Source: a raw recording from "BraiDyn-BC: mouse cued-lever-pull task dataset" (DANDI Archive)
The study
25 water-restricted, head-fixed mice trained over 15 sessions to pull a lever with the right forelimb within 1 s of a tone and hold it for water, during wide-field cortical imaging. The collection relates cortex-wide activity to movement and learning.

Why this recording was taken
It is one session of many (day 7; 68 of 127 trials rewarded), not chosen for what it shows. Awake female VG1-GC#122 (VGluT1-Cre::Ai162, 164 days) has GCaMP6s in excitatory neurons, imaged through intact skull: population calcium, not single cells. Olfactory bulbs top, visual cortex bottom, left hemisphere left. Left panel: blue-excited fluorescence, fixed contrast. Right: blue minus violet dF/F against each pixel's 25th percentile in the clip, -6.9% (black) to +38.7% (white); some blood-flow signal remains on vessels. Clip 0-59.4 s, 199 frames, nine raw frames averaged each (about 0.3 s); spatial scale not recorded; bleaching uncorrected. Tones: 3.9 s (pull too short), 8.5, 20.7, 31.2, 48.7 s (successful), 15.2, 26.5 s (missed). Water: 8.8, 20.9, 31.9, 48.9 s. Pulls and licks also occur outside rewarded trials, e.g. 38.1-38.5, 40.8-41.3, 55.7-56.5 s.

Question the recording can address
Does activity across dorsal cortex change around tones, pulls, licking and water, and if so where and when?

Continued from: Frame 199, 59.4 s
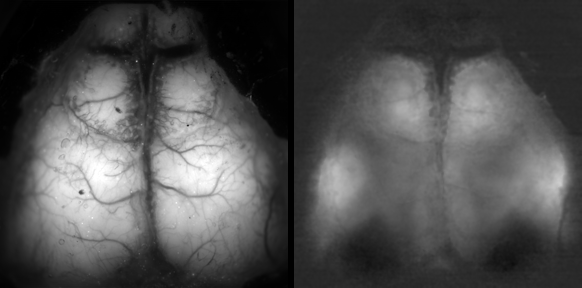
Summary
The dorsal cortex moved between a few mostly two-sided network states, seen as GCaMP6s calcium in excitatory neurons. Medial frontal motor and barrel cortex repeatedly ignited together (3.3, 7.5, 19.2, 29.4, 59.1 s), always in quiet spells: no pull or lick contact, and the load sensor at 0.4-0.5 of its average. The first four bursts collapsed within about 0.6 s of their peak; the last was fading when the clip ended. A near-global surge at 47.1 s also came in a quiet spell, whereas those at 20.4 and 44.4-44.7 s came with pulls and licks, as did a visual-led surge at 8.4-8.7 s.

Pulls had a different signature. Limb somatosensory cortex rose after all ten pull bouts after the clip's opening, rewarded or not, from about -3% just before to about +12% roughly 1 s after onset, averaged over bouts and equal on the two sides. It also rose after one lick bout without a pull (27.2 s), but did not outlast the quiet 47.1 s surge. The midline sinus flashed around pulls and licks and never in the quiet bursts, so motion or blood flow adds to the early movement signal.

Many areas rising within 0.3 s suggests shared thalamic or neuromodulatory drive, while steep falls suggest that this drive was withdrawn or inhibition recruited. Limb activity that lasted or strengthened again during long pulling, licking or body movement points to fresh limb, mouth or postural feedback rather than slow sensor decay.

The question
Partly answered. Activity clearly changes around pulling and licking: posterior, barrel and frontal cortex first, then limb cortex of both hemispheres for as long as movement lasts (for example 9.3-13.2, 21.6-24.9, 32.1-36.6, 49.2-52.8 s). There is no consistent left-forelimb dominance despite the right-forelimb pull. Limb activity followed body movement measured by the load sensor (rank correlation 0.58 over 2 s bins; about 0.8 in two other sessions of this mouse).

Water and a successful cued pull are not needed: the same broad-then-limb sequence followed the too-short pull (4.6 s), a late pull after a missed tone (16.4 s) and uncued pulls (44.3, 55.7 s). The missed tones at 15.2 and 26.5 s had no clear response locked to them. On successful trials tone, pull, licking and water fall within about a second, so a tone or reward signal cannot be separated without averages over many trials.

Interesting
1. Limb cortex dipped below baseline just before most pulls (8 of 10; for example 4.2, 20.1, 30.6-31.2, 48.3-48.6, 55.2 s), at times past the bottom of the display scale. This could be stillness or preparation: in other mice motor cortex is inhibited and body movement declines before self-initiated lever pulls [PMC9671502]. I am fairly sure of the pattern but not its cause, and blood flow may deepen the dips. Test by aligning many sessions to limb and face video, with inhibitory-neuron imaging and independent blood-flow measurement.

2. A quiet burst came 0.6-1.8 s before each of the five tones that the mouse answered, and before neither missed tone. It might mark readiness, but another session of this mouse had a burst before a missed tone, so confidence is low. Because the bursts are large, brief and synchronous, epileptiform events described in some other GCaMP6 lines [PMC5604087] should also be excluded. Test with many trials, pupil and whisker tracking, and field-potential recording.

3. Visual cortex joins some surges but not others: it is among the strongest at 8.4, 20.4 and 47.1 s, yet near or below baseline at 19.2, 29.4 and 59.4 s. Arousal, whisking or visual input might select the network. The difference is clear but rests on few events; test by repeating in darkness.

4. The olfactory bulbs tend to rise 1-2 s after pull and lick bouts, as cortex falls (6.0, 18.0, 45.6-46.2, 57.3 s). Sniffing is possible, though blood flow is an alternative, so confidence is low. Test with respiration recordings and the violet channel alone.

